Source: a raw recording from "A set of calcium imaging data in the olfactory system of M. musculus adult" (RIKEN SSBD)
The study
Two-photon GCaMP imaging in living adult mice compares activity during nasal airflow (natural breathing, artificial sniffing or continuous flow) and during odors at several dilutions, in sensory neurons, their glomerular axon terminals, and mitral/tufted cells.

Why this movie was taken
It is one recording of many, here with increased nasal airflow (rates unknown) as the stimulus; a companion recording uses amyl acetate. The tissue is olfactory bulb glomeruli; that the signal comes from mitral/tufted cell dendrites is inferred. GCaMP brightens when calcium rises; variant and genotype are not recorded. Artificial sniffing, one cycle per 0.6 s, is inferred. Both panels show the same 509 x 24 µm strip (0.66 µm per pixel, enlarged 3x). Top: gray fluorescence. Bottom: dF/F against the 36-41 s mean: black no change, red +30%, yellow +80%, white +150% or more, blue -25%, cyan -50%. The 264 frames, 0.106 s apart and each the mean of 3 scans, cover 36.0-63.9 s of a 70 s recording. Stimulus times are not recorded; onset near 43 s is inferred from other trials in the series, and the end is unknown. The color map is blurred (4 µm); there is no motion or bleaching correction, so tissue shifts or bleaching can also change color.

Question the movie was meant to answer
Does calcium signal in the glomerular layer change when nasal airflow is increased, and if so where, when and in which direction?

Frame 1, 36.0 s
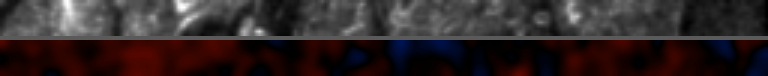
The strip crosses several olfactory bulb glomeruli, the neuropil balls where axons of sensory neurons expressing one receptor type meet the apical dendrites of their mitral and tufted cells. Textured GCaMP-filled neuropil lies in patches separated by darker gaps, which are probably borders, vessels or unlabelled cells. A small ring-shaped profile looks like a cell body with a dim nucleus, perhaps a juxtaglomerular or tufted cell. The signal probably comes from mitral/tufted dendrites, where glutamate from sensory axons drives calcium entry, while local interneurons shape and can suppress that drive.

Air alone can engage this circuit: in other work, about half of olfactory sensory neurons respond to mechanical stimuli in vitro (PMC12506969), so faster flow could excite some glomeruli and, through inhibition, quiet others. This trial asks which happens here.

For now the tissue is in its resting state, inside the reference window and before the inferred flow increase. Calcium signal is slightly above the 5 s mean in much of the neuropil, most (7-9%) in the patch just beyond the brightest glomerulus, about 4% in the brightest glomerulus itself, and slightly below the mean in the neuropil before the ring-shaped cell. Such small, mixed deviations fit ongoing sniff-coupled or spontaneous activity, but noise or slight tissue movement could also produce them.

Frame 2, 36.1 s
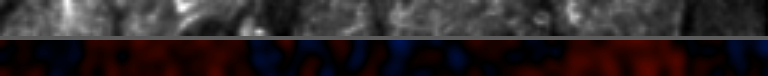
The glomeruli are still at rest, and no airflow response can be identified over this tenth of a second. The brightest glomerulus has already lost the slight elevation noted earlier, going from about 4% to 1%, and the patch beyond it has eased from 7% to 4%. Falls this small could be weak calcium transients being cleared from mitral/tufted dendrites after a sniff, or noise or a small tissue shift; one frame does not separate them.

The neuropil between the ring-shaped cell body and the next dark gap is instead slightly higher and more evenly raised, at about 6%. Because the rise largely stops at that gap, it could be weak shared input to the mitral/tufted dendrites of one glomerulus, perhaps arriving a little later than in its neighbours. One frame cannot show that: sniff-driven input should rise and fall over a few frames and recur about every 0.6 s.

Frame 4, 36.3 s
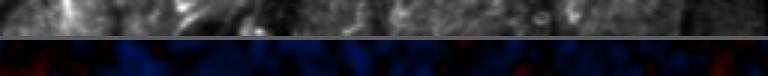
The glomeruli remain at rest, and several have sunk together into a shallow trough. The glomerulus past the ring-shaped cell has fallen from about 6% to 2% below its mean in 0.2 s, and the patch beyond the brightest glomerulus and the mid-strip glomerulus are already 3-4% below theirs. A small calcium transient that fades within 0.2 s is what weak sniff-driven input to mitral/tufted dendrites would leave behind, so the fading does not count against it.

The dip is not uniform: the brightest glomerulus and the dim far end sit at or just above their means, which argues against a detection change affecting the whole strip. The tissue shifts by less than 0.1 µm in plane, too little to explain it easily, although a focus shift from breathing or pulse is not excluded. A trough between sniff-locked inputs is therefore the better reading, but it has to recur about every 0.6 s. This fluctuation is the baseline that any airflow response must exceed.

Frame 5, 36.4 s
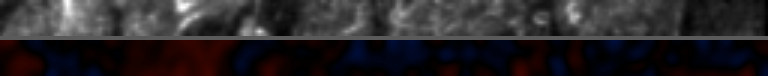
The glomeruli are still at rest, and the shallow trough is already ending. The patch beyond the brightest glomerulus, up to the bright curved process bordering a dark profile, has gone from about 3% below its mean to 4% above it in 0.1 s, and the mid-strip glomerulus is back near its mean. The glomerulus past the ring-shaped cell lags, still only at baseline. Because recovery is uneven, a detection change affecting the whole strip equally cannot be the explanation.

GCaMP can rise within 0.1 s, so weak synaptic drive to the mitral/tufted dendrites of this patch is likely, perhaps from a sniff. The 7% rise fills the patch rather than tracing its curved edge and is several times its frame-to-frame scatter of about 1%, while the tissue hardly moves in plane, so noise or lateral movement is the weaker reading. A calcium transient should linger here over the next few frames, and a sniff-driven one should return about 0.6 s later.

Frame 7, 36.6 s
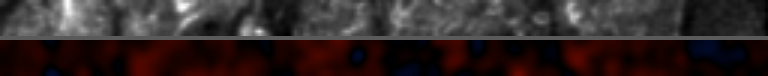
The glomeruli are now probably receiving a weak shared input, still well before the inferred flow increase. The patch beyond the brightest glomerulus has stayed above its mean since 36.4 s, peaking near 6% at 36.5 s and easing slightly since, so it passes the persistence test. Glomeruli farther along followed about 0.1 s later, including the one past the ring-shaped cell, which is still rising at 5%. The one before that cell lagged and remains mixed, and the dim tissue at the far end stays at baseline.

Slight elevation at 36.0 s, a dip at 36.3 s and this rise fit a cycle of about 0.6 s, as expected if each sniff drives sensory axons and, through them, mitral/tufted dendrites. That strengthens the sniff-locked reading of the earlier dip. One cycle is not a rhythm, however, and although the tissue moves too little in plane to mimic the rise, a rhythmic focus shift could still contribute. Another dip near 36.9 s and rise near 37.2 s would strengthen the case.

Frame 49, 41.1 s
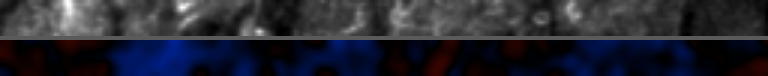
The glomeruli are still in their resting state, with no sign of the airflow response, and a steady cycle of about 0.60 s has now run through some seven repeats since 36.6 s. The lower signal now is a different phase of that cycle, not lasting suppression. The patch beyond the brightest glomerulus swings most, by about 10% from trough to peak: it was low at 40.5 s, returned to around its mean by 40.7-40.8 s and is low again now. So regular a recurrence strongly supports each sniff briefly driving sensory axons and their mitral/tufted dendrites; sniff-locked activity without odor is known from both sensory axons and bulb output neurons (PMC7378796).

Strength and timing differ along the strip. The mid-strip glomerulus and the one past the ring-shaped cell swing by about 7-9%, the latter lagging the patch by nearly 0.1 s, and the one before that cell barely cycles. Glomeruli could differ this way through receptor type and local inhibition. Because the rhythm stops at glomerular borders and the tissue moves by only a few hundredths of a micrometre with it, neither lateral movement nor a detection change can be its main cause.

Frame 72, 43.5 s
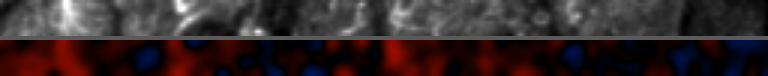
The glomeruli have reached the inferred time of the flow increase, and two may be starting to gain calcium, but a response is not yet established. The brightest glomerulus, only 1-2% above its mean from 43.2 to 43.4 s, has jumped to about 9%. The one before the ring-shaped cell, which barely cycled earlier, is now up by about 7% on average and about 14% at one edge, several times its resting scatter. If airflow is the cause, stronger mechanical drive to some sensory axons could be recruiting their mitral/tufted dendrites.

The patch beyond the brightest glomerulus kept its sniff-rate cycle instead: low at 42.9 s, high at 43.1-43.2 s, low at 43.4 s and now rising again. The glomerulus past the ring-shaped cell also rose near 43.2 s, then fell back, and is only at baseline. These differences argue against a uniform detection change, but the strongest gains follow bright processes and edges, and the tissue shifts by about 0.1 µm at this moment, so movement could contribute. A genuine response should outlast the next 0.6 s cycle and exceed this fluctuation.

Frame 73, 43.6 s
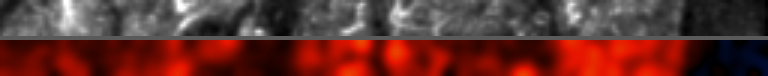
Most glomeruli now gain calcium almost together, the first change clearly above the resting flicker and the best evidence so far of an airflow response. The glomerulus past the ring-shaped cell, near baseline at 43.5 s, reaches about 30% or slightly more within 0.1 s. The neuropil before that cell also brightens, though unevenly, and the brightest glomerulus gains less. The early risers at 43.5 s therefore did not predict where the rise would be strongest.

The rise fills the neuropil rather than tracing its edges, while the ring-shaped cell and bright processes stay in place, so movement is a weaker explanation. The dim far end stays at or below its mean, which argues against a uniform detection change. Probably a synchronous volley from sensory axons releases glutamate across glomeruli, depolarizing mitral/tufted dendrites and admitting calcium. Broad recruitment suits mechanical drive shared by many receptor types. One strong sniff could look the same until later cycles show whether it is sustained or repeats.

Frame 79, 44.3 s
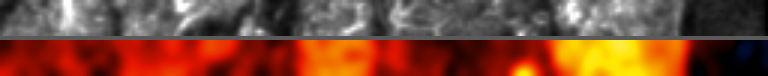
The airflow response now outlasts one sniff cycle and separates the glomeruli by strength and by persistence, so a single strong sniff no longer explains it. The glomerulus past the ring-shaped cell climbs fastest, to nearly 70% overall and close to 80% in its core by 43.9-44.0 s, then holds there. The compact mid-strip glomerulus between two dark gaps reaches about 45% by 43.8 s, sags to 30% by 44.1 s and recovers to 50% by 44.3 s. The patch beyond the brightest glomerulus and the brightest one itself cycle in step with it, with peaks about 0.6 s apart. The neuropil before the ring-shaped cell does not: it peaked near 20% at 43.8 s and is already decaying, with no second peak.

Probably each sniff delivers a volley from sensory axons to the mitral/tufted dendrites. In the strongest glomerulus, calcium entry from successive volleys or continued firing may fill the troughs, with slow indicator decay helping. Its sharp borders and the near-baseline far end argue against movement or a detection change as the main cause. Such unequal gains suggest receptor-dependent sensitivity to airflow, as reported for sensory axons in other work (PMC13116878), or differing local inhibition.

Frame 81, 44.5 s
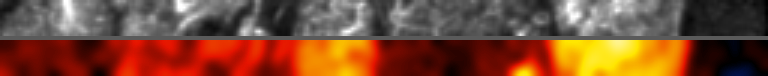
The airflow-driven glomeruli have just passed a second shared peak, with each following the sniff at its own lag. The mid-strip glomerulus peaked at 60% at 44.4 s and is starting to ease, and the patch beyond the brightest glomerulus and the brightest glomerulus itself peaked with it and are already falling, from 30% to 26% and from 20% to 13%. The strongest glomerulus runs about 0.1 s later, still edging up to 74% overall and nearly 85% at its core. The neuropil before the ring-shaped cell took no part in this peak and keeps sinking, to about 10%.

Probably the same sniff volley reaches all of them, and the delay reflects slower sensory drive or later mitral/tufted firing in the strongest glomerulus; the same lag was present at rest. The neuropil before the ring-shaped cell probably adapted quickly or was curbed by local interneurons after the first volley. No glomerulus drops clearly below baseline, so net suppression is not shown.

A compact profile beside the ring-shaped cell stays near 80% while its surroundings fade, suggesting a separately driven cell body or dendrite. The dark gap before the mid-strip glomerulus also rises to about 26%, but its low resting signal makes dF/F sensitive to fine processes, out-of-focus light or slight movement.

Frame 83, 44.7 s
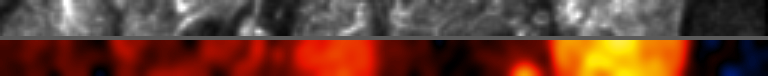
The glomeruli are now entering a shared trough between inputs, with mitral/tufted dendrites probably clearing calcium faster than it enters. The compact mid-strip glomerulus falls from nearly 60% to about 35% in 0.2 s, and the weaker neuropil has dropped from its 20-30% peak to half that or less. The mid-strip glomerulus last sagged at 44.1 s, so a dip about 0.6 s later supports sniff-locked volleys continuing during the airflow response. Processes stay in place, making movement an unlikely main cause.

The strongest glomerulus loses only a little, mostly outside its core, which remains near 80%. Because its neighbour decays so quickly, slow indicator decay now explains this plateau less well; continued firing or transmitter release from its sensory axons is likelier.

The compact profile beside the ring-shaped cell also fades, so it probably shares the sniff timing despite its stronger response. No glomerulus falls clearly below baseline.

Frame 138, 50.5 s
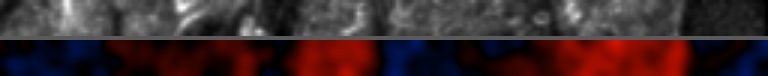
The airflow response has largely subsided, although sniff-linked cycling continues in the glomeruli it drove most. The glomerulus past the ring-shaped cell held its plateau only until about 45.1 s, halved by 46 s and now averages about 16%, cycling between roughly 10% and 20%. The mid-strip glomerulus sank more gradually to a similar average, cycling between about 7%, as at 50.1 s, and 22-25%, as at 49.8 and 50.4 s. The brightest glomerulus and the neuropil before the ring-shaped cell were back at baseline by about 46 s, and the compact profile beside that cell has fallen to about 10%.

The standing elevation has shrunk far more than the sniff-by-sniff swing, which in the mid-strip glomerulus is still about 17% against 23% early in the response and 8% at rest. Volleys from sensory axons therefore probably still reach these mitral/tufted dendrites strongly, but calcium is cleared between them. Sensory neuron adaptation, presynaptic inhibition of their terminals or a return to lower flow could all explain the loss; for prolonged odor, glomerular habituation has been traced mainly to the sensory neurons (PMC4585128).

The neuropil just past the mid-strip glomerulus sits about 2% below baseline in the latest cycle, within its resting scatter and no lower than the dim far end, so it gives no evidence of suppression.

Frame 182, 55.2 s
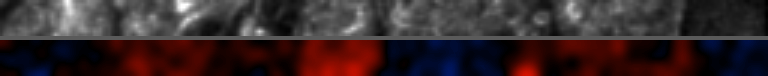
The mid-strip and strongest glomeruli have now lost most of their sustained calcium elevation, leaving sniff-linked cycling near baseline. The mid-strip glomerulus still peaks at 15-20% but falls to about 2% at 54.9 s, whereas its trough at 50.1 s was near 7%. Its swing has shrunk only modestly, from about 17% to 13-14%, so sensory volleys probably still drive its mitral/tufted dendrites, which now clear the calcium between inputs.

The formerly strongest glomerulus has sunk further, from about 20% to 7-12% at its peaks, with troughs at baseline. Adaptation or stronger inhibition may be greater here, but lower airflow could also be responsible.

The compact profile beside the ring-shaped cell has kept cycling through this interval, reaching about 30% at 52.2 s, dipping at 54.9 s and near 20-30% again now, so its cell or dendrite is still driven with the sniff. The neuropil just past the mid-strip glomerulus remains 2-3% low, close to its resting scatter, without proving suppression.

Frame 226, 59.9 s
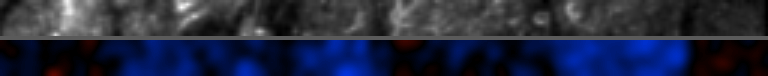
The glomeruli that airflow excited most have fallen below their resting calcium level, the first clear decrease in this trial. The change came abruptly at about 56.0 s: the glomerulus past the ring-shaped cell went from 2% above baseline to 9% below it within 0.3 s and reached 14% below by 56.7 s. The mid-strip glomerulus, the patch beyond the brightest glomerulus and the compact profile beside the ring-shaped cell dropped with it, the mid-strip one then drifting lower. In the latest sniff cycle the strongest glomerulus sits 13-17% below baseline and the mid-strip one 9-17% below.

The sniff-by-sniff swing shrank at the same step, from about 9% to 3% in the strongest glomerulus, 16% to 6% in the mid-strip one and 11% to 6% in the patch, below even their resting swings. Both standing and sniff-locked drive to these mitral/tufted dendrites have therefore fallen together, probably because the increased flow ended or was reduced. Resting calcium included ongoing sensory drive, so adapted sensory axons or lingering inhibition could then leave less than before.

The brightest glomerulus stays near baseline, the neuropil before the ring-shaped cell is only 3-5% low, the dim far end is slightly raised and structures stay in place, which argues against uniform bleaching or lateral movement, though a sudden local focus shift remains possible.

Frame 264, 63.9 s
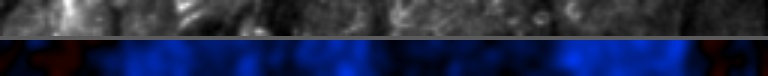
The glomeruli that airflow excited most are still below their resting calcium level and show almost no recovery, now nearly 8 s after the drop at 56.0 s. The glomerulus past the ring-shaped cell stays about 12-16% low throughout the latest sniff cycle, and only the patch beyond the brightest glomerulus has crept back by a few percent. So long a deficit makes a brief after-hyperpolarization of mitral/tufted dendrites unlikely as the sole cause. Adapted sensory axons, prolonged inhibition or weaker ongoing airflow fit better, although a local focus change remains possible.

Sniff-linked input persists on this lowered baseline with the same 0.6 s period. The brightest glomerulus and the patch beyond it rise to a peak near 63.6 s, then fall, and the mid-strip glomerulus becomes less depressed before sinking again by 63.8 s. The dim far end is highest near 63.2 s and changes more slowly than the sniff, so it may reflect a slow focus drift but does not explain the sniff-rate cycle.

Overall, the trial supports a strong, glomerulus-specific calcium rise from about 43.6 s, probably driven by airflow, followed by an abrupt late decrease whose cause remains unresolved.

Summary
In glomeruli, sensory axons release glutamate onto mitral/tufted dendrites, the probable source of this signal; calcium enters, and local interneurons limit the drive. At 36.0-43.4 s several glomeruli cycled steadily every 0.60 s, by about 10% in the patch beyond the brightest glomerulus and 7-9% in the mid-strip and later strongest ones, while the neuropil before the ring-shaped cell hardly cycled. In-plane movement was far too small to explain this, so it is probably sniff-locked input. At 43.6 s most gained calcium almost together. The glomerulus past the ring-shaped cell reached about 73% (85% in its core) and the mid-strip one 60%; the patch reached 30% and the rest about 20%. The strongest held its plateau only until about 45.1 s and halved by 46 s. By 50.5 s these two averaged about 15%, and by 55.2 s their troughs were near baseline, with cycling preserved. At 56.0 s both, together with the patch and a compact profile beside the ring-shaped cell, stepped below rest, and their sniff-locked swing fell below its resting size. They stayed low to 63.9 s, the strongest by 12-18%. Because the step was sudden and spared other tissue, bleaching or slow drift explains it poorly; airflow drive probably fell then.

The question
Partly. Calcium signal clearly changes. It rises in most glomeruli at 43.6 s, most strongly in the glomerulus past the ring-shaped cell and next in the mid-strip one, while the dim far end stays near baseline. In the weakest glomeruli the gain is gone by about 46 s; in the driven ones it fades over 45-55 s and turns into a decrease at 56.0 s. The pattern is stimulus-specific: in the companion amyl acetate recording of the same strip, the neuropil before the ring-shaped cell is driven strongly and the strongest glomerulus here is not excited. Linking the rise to airflow still relies on an inferred onset near 43 s, and one trial cannot show repeatability. The decrease is real in the signal and probably follows the end of the stimulus, since odor-driven glomeruli in the companion recording also fall at about 54.5-55.5 s, but the end time is not recorded. Suppression during the rise was not shown. The mitral/tufted source is also inferred.

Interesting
1. At 56.0 s the driven glomeruli drop abruptly below rest for about 8 s, and the sniff-locked swing of the strongest shrinks to about 3% from 8% at rest. The patch beyond the brightest glomerulus drops similarly, near 56 s, in the odor recording. Ongoing sensory drive may fall when the stimulus ends, through adapted axons or lasting inhibition. I am confident of the step, moderately of the stimulus end, and not of the cause; a sudden focus shift remains possible. Log flow, vary its duration and image sensory terminals with a reference dye.

2. Resting rhythm does not predict the airflow response. The patch cycles most at rest but its swing barely grows (10% to 12-15%), while the mid-strip swing doubles (8% to 17-23%) and the neuropil without a rhythm responds only briefly. The strongest glomerulus loses more of its standing gain than the mid-strip one and lags the patch by nearly 0.1 s at rest and during the response. Adaptation or presynaptic inhibition may grow with drive. Confidence is high for the differences and low for the cause. Repeat graded flow steps, imaging terminals and dendrites while blocking GABA-B receptors.

3. A compact profile beside the ring-shaped cell stays near 80% at 44.5 s while its surroundings fade, keeps cycling with the sniff to 55.2 s and drops at 56.0 s with the driven glomeruli. It could be a separately driven tufted or juxtaglomerular cell. Confidence is low, since neuropil or focus changes could contribute. Sparse labelling, z-stacks and targeted recording would test this.

